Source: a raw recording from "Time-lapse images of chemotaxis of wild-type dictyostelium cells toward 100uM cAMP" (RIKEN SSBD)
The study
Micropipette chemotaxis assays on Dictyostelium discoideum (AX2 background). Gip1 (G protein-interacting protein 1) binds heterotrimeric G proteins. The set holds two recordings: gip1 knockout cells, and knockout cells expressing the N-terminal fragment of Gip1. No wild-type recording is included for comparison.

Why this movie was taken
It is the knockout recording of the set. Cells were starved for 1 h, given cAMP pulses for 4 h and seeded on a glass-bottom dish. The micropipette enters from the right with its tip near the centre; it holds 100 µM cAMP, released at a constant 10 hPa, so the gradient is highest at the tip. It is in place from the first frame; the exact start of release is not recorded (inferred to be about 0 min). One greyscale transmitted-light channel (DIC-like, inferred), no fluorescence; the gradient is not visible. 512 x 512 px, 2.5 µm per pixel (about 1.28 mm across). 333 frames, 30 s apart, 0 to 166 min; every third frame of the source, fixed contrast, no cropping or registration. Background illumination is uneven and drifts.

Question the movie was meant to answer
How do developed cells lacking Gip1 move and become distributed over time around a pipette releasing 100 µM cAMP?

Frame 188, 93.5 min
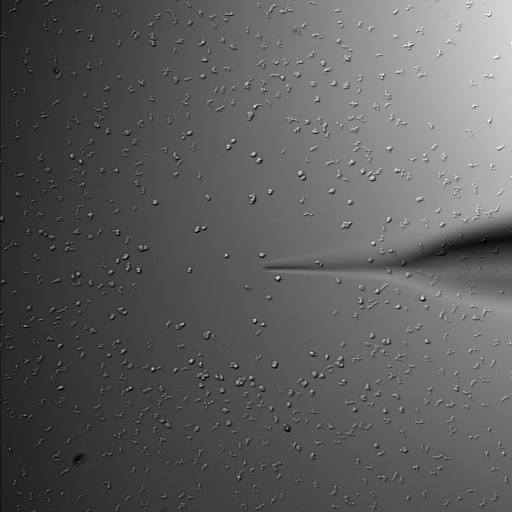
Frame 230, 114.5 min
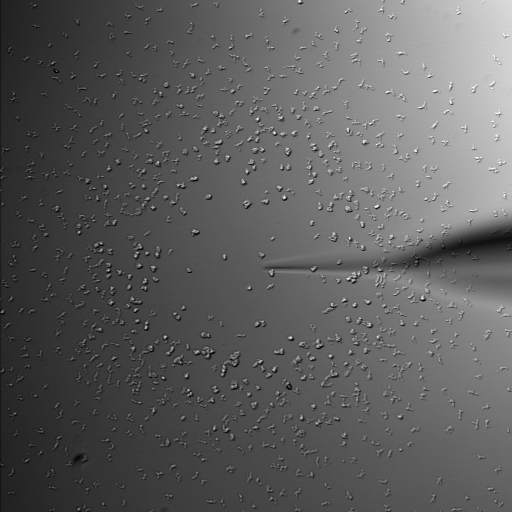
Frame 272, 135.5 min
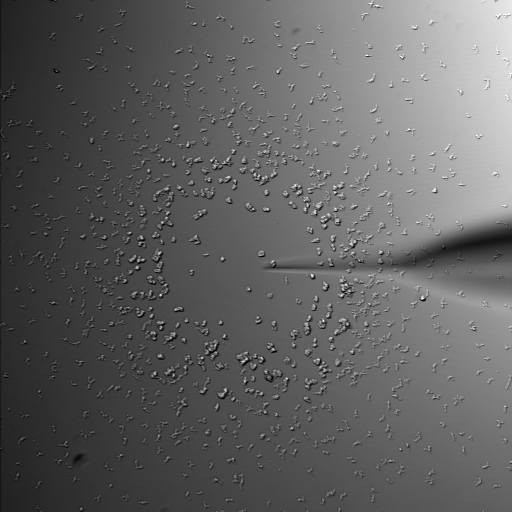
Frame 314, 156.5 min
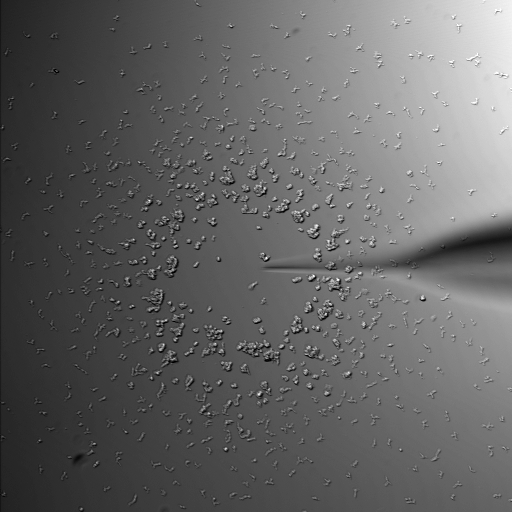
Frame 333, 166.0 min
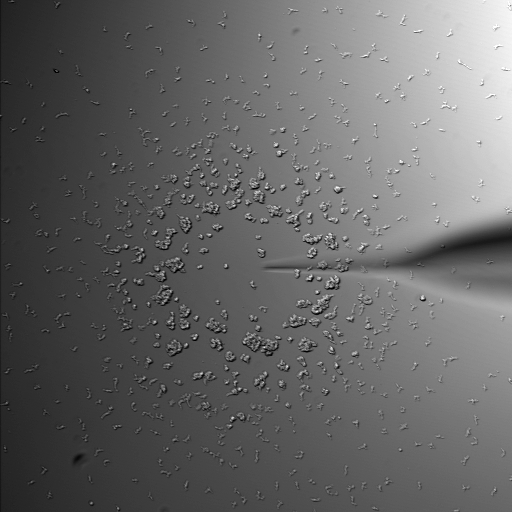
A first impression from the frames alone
Cells stall in a ring whose inner edge creeps inward under nominally constant release. Seen: the lower belt is well formed by 93.5 min and the upper band closes in later, yet both slow at comparable distances, leaving a nearly empty core. Fast approach continues outside the ring, and the edge still contracts slowly to 166 min. Established: gip1 knockout cells steer poorly at high cAMP. Inference: slowing at similar radii despite different arrival times favours a local cAMP threshold over incomplete arrival. From a constant source a diffusing saturated zone should hold steady or widen, so contraction suggests adaptation, weaker release, or the crowded ring acting as a cAMP-degrading sink that draws the boundary in.

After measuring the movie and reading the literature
Ring shrinks because slowed cells keep creeping inward
In the one recording of amoebae lacking Gip1, cells slow progressively as they near a pipette releasing an attractant and pile up in a ring, which then tightens mainly because the slowed cells still creep inward; in the only other recording, of a related line, creep at a fixed pace was not enough to explain the tightening.

Untestable here: whether the slowing is caused by cAMP level, or is specific to loss of Gip1. No gradient was imaged, dose was not varied and there is no wild type; each line has one recording.

What is seen is a ring of gip1-null cells that tightens. Its half-maximum inner edge goes from 281 µm at 90 min to 235 at 113 and 175 at 136.5. The lower side forms first and the upper side catches up by about 120 min.

The cells at the edge have mostly not stalled. Of 194 eight-minute tracks starting 150-300 µm from the tip at 90-137 min, 156 moved inward by more than 5 µm; inside 150 µm only 7 of 30 did. Over half of track starts were lost, so this count favours separable cells, but short links show the same graded slowing. Cells lose both speed and direction. More neighbours do not generally mean slower approach.

The first reader took contraction to imply a changing field. In the knockout movie that is not needed at 90-137 min. Velocities measured at 90-113 min predict an edge of 182-186 µm at 136.5 min; 175 was observed. The reverse test predicts 218-224 µm against 235. The inner velocity profile itself shows no inward shift (stretch 0.98-1.08).

This does not carry over to the second movie. With the N-terminal Gip1 fragment, a fixed profile predicts 147-150 µm and 103 is observed, and the inner profile shifts inward from 1.58 to 0.95. So the ordinary explanation holds in 1 of 2 movies, and a changing field or changing cells remains likely in the other.

The reader's argument from equal radii is only partly supported. Upper and lower cells are similar at matched distance, but left-hand cells approach about half as fast as upper cells at 200-300 µm (1.7 against 3.5 µm/min at 90-105 min). Distance dominates without explaining everything.

Both movies also show a long early period with little approach, then approach beginning farthest out. Attractant breakdown, cell recovery or falling release all fit. A delay before saturated cells can steer is known for folate-degrading cells (PMC4794234). A brief slowing at 138-150 min has no established cause.

The nearest paper opened, PMC6219514, already reports that gip1-null cells chemotax poorly near a 100 µM cAMP pipette and, by its caption and Methods, sorts index and speed by distance. The probable original paper was unreadable. The result is mainly a known defect, with an ordinary account of contraction in one recording.

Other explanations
1. Boundary drawn in by weaker release, adaptation or degradation. In the main movie at 90-137 min the inner stretch stays 0.98-1.08, against a fall of about a third in edge radius: about 12% as main cause there. In movieS4 it is favoured: inner stretch 1.58 at 90-105, 1.20, 1.05, then 0.95 at 135-149 min: about 65%, causes not separated. Before 90 min it is live in both movies (about 60%), but early stretch fits are degenerate.
2. Crowding or adhesion. For: clumps by 135-166 min. Against: at 200-250 µm, speed is 1.8, 2.0 and 3.3 µm/min for 0-2, 3-5 and 6-8 neighbours; at 300-350 µm 3.8, 3.9 and 3.9. At 350-400 µm it is slightly lower with neighbours (5.8 for 0-2, 5.2 for 3-8). Clumped cells are poorly separated. About 8%.
3. Arrival history alone. Up and down agree roughly at 300-400 µm (5.2 and 4.4 at 90-105 min), less well with the left at 200-300 µm. About 7%.
4. Flow or tip geometry. Radial outflow was not measured. A rightward mean of about 0.5-1 µm/min is present later, partly expected because the right-hand pipette sector is excluded. It could contribute to the left-right difference; below 10% as cause of the ring.
5. Detection or linking bias. Tracks lose over half of starts; isolated cells and short links agree. About 5%.
6. The 138-150 min dip as a brief rise in effective cAMP: 1.31-fold stretch beats amplitude scaling (chi2 27 against 61), but inner and outer stretches differ (1.55 and 1.30), so one common stretch is imperfect. A cell sat on the tip before, during and after. About 40%.

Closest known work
PMC6219514 (opened) is nearest: gip1-null cells, same pipette dose; reduced chemotaxis near the tip, and loss above 3 µM cAMP in droplets. Left as new: only the kinematic account of edge contraction in one movie, and the delayed approach; neither appeared in the passages read, and the 2016 paper was unread.
PMC8369479 (opened): review stating that gip1-null cells lose chemotaxis especially at higher cAMP.
PMC8362602 (opened): c2gapA-null cells chemotax poorly in gradients from sources above 1 µM; different gene, linear gradient.
PMC4794234 (opened): folate-degrading cells overcome saturation after a delay. Same idea as the early delay; differs in attractant, lack of a pipette and direction.
PMC4992739 (abstract opening only): model of single cells modifying a local attractant field by breakdown.

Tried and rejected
First segmentation replaced; a parallel run gave no output and was redone serially. The first edge prediction was withdrawn as a test because it mixed two edge definitions (15% start, half-maximum end) and used velocities from the interval it predicted; replaced by the split-interval test with one definition. The 15% edge is unstable at low density. Whole-profile stretch was dominated by outer cells, so an inner-only fit was added. Outer stretch in movieS4 is uninformative (bounds 0.40-1.85 in middle windows, flat profile). Aspect ratio showed only a mild early change, so visible early rounding is not used. Tip blockage is not claimed for the dip. Source sampling, excerpting and projection: every third frame at 30 s could break tracks but cannot create the ring, which is visible in single frames; there is no projection. Averaging over angle hides the sector differences reported above, and mixes resident with arriving cells.

